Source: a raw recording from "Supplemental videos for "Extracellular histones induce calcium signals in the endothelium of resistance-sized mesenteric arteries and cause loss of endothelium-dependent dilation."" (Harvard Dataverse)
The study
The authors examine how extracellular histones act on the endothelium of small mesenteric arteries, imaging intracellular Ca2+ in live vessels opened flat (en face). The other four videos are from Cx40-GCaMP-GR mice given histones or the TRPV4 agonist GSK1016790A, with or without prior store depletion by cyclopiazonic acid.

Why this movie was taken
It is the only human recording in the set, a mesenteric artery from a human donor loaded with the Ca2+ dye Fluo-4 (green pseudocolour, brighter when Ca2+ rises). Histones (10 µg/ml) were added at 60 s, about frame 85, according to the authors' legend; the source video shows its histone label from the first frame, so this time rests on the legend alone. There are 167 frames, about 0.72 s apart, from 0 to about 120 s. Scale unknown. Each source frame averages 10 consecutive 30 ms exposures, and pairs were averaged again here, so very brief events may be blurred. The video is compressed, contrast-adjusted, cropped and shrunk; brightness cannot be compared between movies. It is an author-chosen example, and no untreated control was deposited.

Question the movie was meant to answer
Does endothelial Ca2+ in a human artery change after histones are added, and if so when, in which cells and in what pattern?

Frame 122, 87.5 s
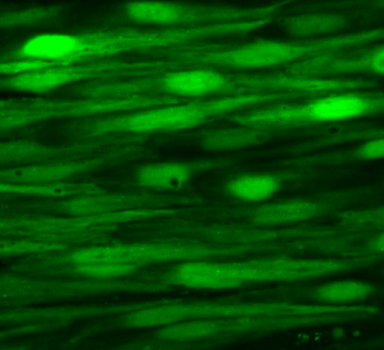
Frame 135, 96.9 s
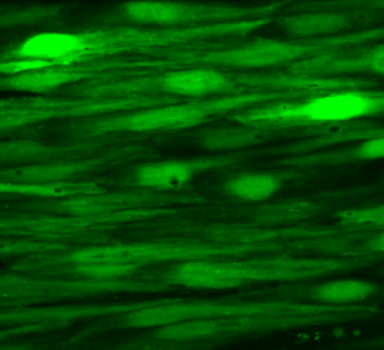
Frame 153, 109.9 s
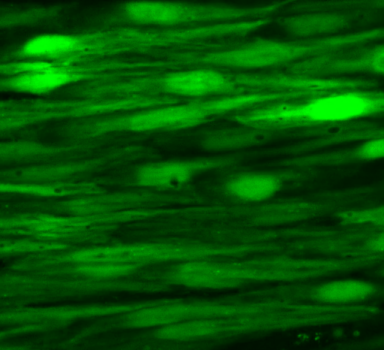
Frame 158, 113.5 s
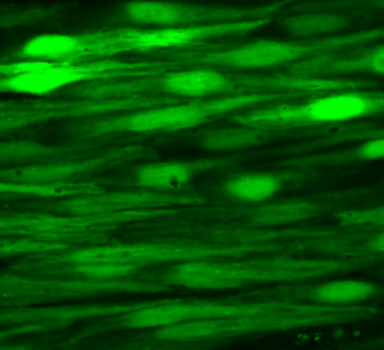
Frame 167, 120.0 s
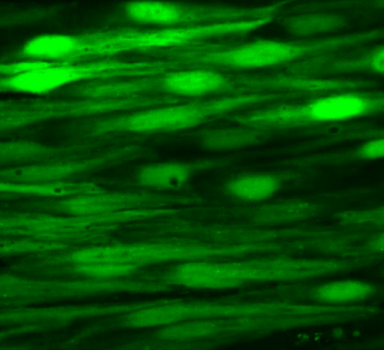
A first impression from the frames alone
Ca2+ ignites in a non-nuclear stretch of strand, spreads both ways, and bordering cells follow in order. Seen: a short stretch lights at 112.8 s, is brighter and wider at 113.5 s, and reaches the tapering tip by about 116.4 s. The top-edge, oval-nucleus and large-nucleus cells then rise in order of distance. Nuclear thickness or dye behaviour cannot explain this start. Inference: it may be a specialised trigger site, such as an IP3-receptor cluster, a TRPV4 influx site, a contact with muscle, or a local histone-membrane lesion. It is the clearest local start in the movie and appears about 53 s after the stated addition.

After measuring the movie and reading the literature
Calcium wave starts locally in one artery cell
In an artery from a human donor, calcium rose first in a patch of what is probably one lining cell and ran both ways along it in about 3 seconds, as it did in 7 of 8 other bright events measured in the same movie, two of them before histones were added, so this looks like ordinary calcium signalling.

What cannot be tested comes first. There is no nuclear or membrane stain, no blocker, no labelled histone, no scale, no untreated control and no other movie. The cause and the identity of the start site are therefore untested, and the count for this event is one.

What is seen is solid. At 112.8 s a patch of a long streak in the upper field lights by about 100 grey levels while the right end does not change; the brightening then moves both ways. Scaled to each point's own maximum, half-rise is earliest at x=164, 0.9 s later at x=116 and 2.7 s later near the tip [7]; three of three parallel tracks show this, less exactly at the tip itself [26]. Drift and saturation do not explain it [11, 26]. Averaging into 0.72 s frames cannot create an ordered delay of several frames, though it may hide a smaller start, so the patch size is an upper limit. Compression could affect only the faintest changes. The movie is an author-chosen excerpt, so how common such events are cannot be inferred.

It is not special within the movie. I applied the same test to ten large events; nine could be measured, and eight of nine start at a seed and spread both ways [26]. Two of these eight begin before the stated addition: one at 23 s, another only about 1 s before it. This argues against a histone-specific form of event, but not against histones having fired this cell.

Several measurements go against the reader. The patch is nucleus-sized and sits on a shallow baseline hump [12, 21, 26], so a non-nuclear start is not secure. My own earlier comparison, the 23 s event, also sits on a locally bright baseline [26]. Neighbours do not follow clearly by distance: the farthest crosses threshold first, though half-rises do run top, large, oval. One of the three was already climbing and rose no more than usual [16]. The top and oval rises are real and local [16], but the oval cell had risen more before.

A neighbour fires 2.9 s earlier [8, 12]. The faint rise one frame before the patch lights is no larger than changes seen in 6 to 16% of earlier frames [26], and points between rise later than both ends [7]. A hidden trigger is possible, not shown.

The streak behaves as its own cell: two of two upper-left bursts stop near x=100 [21], though its territory is longer than the cleanest comparison cells. The nearest paper opened, on rat mesenteric endothelium, describes waves from fixed sites within single cells that rarely spread [23]; human arteries show whole-cell waves without histones [22]. What remains new is one more example, in a human artery with histones. The source paper could not be read [6].

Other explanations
1) Set off by a firing neighbour (about 0.2 that it contributed; compatible with the main explanation; lowered from 0.35). For: the lower-left cell fires 2.9 s earlier [8, 12]; the border half-rises at about 156.5-156.9, near the patch's 156.6 [7]. Against: points between rise later (157.4-157.9) [7], so no continuous front; the f156 precursor is within ordinary fluctuation [26].
2) Start in or over a dim, defocused nucleus (about 0.3; compatible with the main explanation). For: nucleus-sized patch and mild baseline hump [12, 21, 26]. Against: no smooth oval outline at rest or during the event [11]. Thickness or nuclear dye alone cannot order the normalised half-rise times.
3) Histone-membrane lesion or pore (about 0.07). For: follows the stated addition by about 53 s. Against: 8 of 9 events have the same form, including f33 about 37 s before addition [26]. Not excluded for this event; no labelled histones or control.
4) TRPV4 entry site, IP3-receptor cluster or muscle contact: cannot be separated here.
5) Artefact of drift, saturation, averaging or compression (<0.03 for the spread): shifts are <=0.05 px, nearly all pixels unsaturated [11, 26], and the delay spans 1.3 to 3.8 averaged frames [7]. Averaging can hide a smaller or earlier start inside one 0.72 s frame, so the patch size is an upper limit.

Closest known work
Nearest: PMC6341391 (opened, passages [23]): en face rat mesenteric endothelium with Cal-520. Partial and whole-cell waves start from discrete initiation sites within cells, one shown by a kymograph along a cell; on rare occasions they appear to spread to neighbours. About 85% of sites lie within 5 um of an elastic lamina hole; events persist in Ca2+-free bath. Same: local start, travel along the cell, some neighbour involvement. Differs: rat, unstimulated, 20 Hz, no histones. Left as new: only the same kind of event in one human mesenteric artery recording with histones.
PMC9040708 (opened, passages [22]): open human peripheral arteries show basal signals from focal transients to whole-cell waves. Same: human intima, range of events without histones. Differs: other arteries; no start-site mapping seen in the passages.
PMC12243451 (opened, passages [19]): IP3-evoked waves pass between cells in intact resistance arteries, about 73 um/s. Differs: caged IP3, no histones.
PMC12338662 (opened, but the passages found were mainly references [18]; abstract in [14, 24]): histones deform endothelial membranes and may let Ca2+ in; bears on the lesion rival.
PMC5686115 (not opened, abstract [17]): Ca2+ signals begin at immobile IP3 receptors.
PMC6620684 (source) and PMC10200710 could not be opened [6, 25].

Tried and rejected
First ROI set [5] used coordinates read from a rescaled panel; discarded for [7, 8, 11, 16, 26]. Streak as part of the upper-left cell: not supported in 2 of 2 bursts [21]. Wave running in from the left: intermediate points rise later than both ends [7]. Sub-threshold precursor at f156: not distinct from earlier fluctuations (16% and 6%) [26]. f33 as a clean non-nuclear start: withdrawn, baseline is locally high [26]. Local start as special to this cell: 8 of 9 events show it [26]. Drift, repeated frames, saturation: checked [1, 4, 11, 26]. The automatic half-max outlines for f157 and f112 in [16] took in neighbouring cells and were not used; the f112 result in [26] may also be influenced by the adjacent f109 cell.

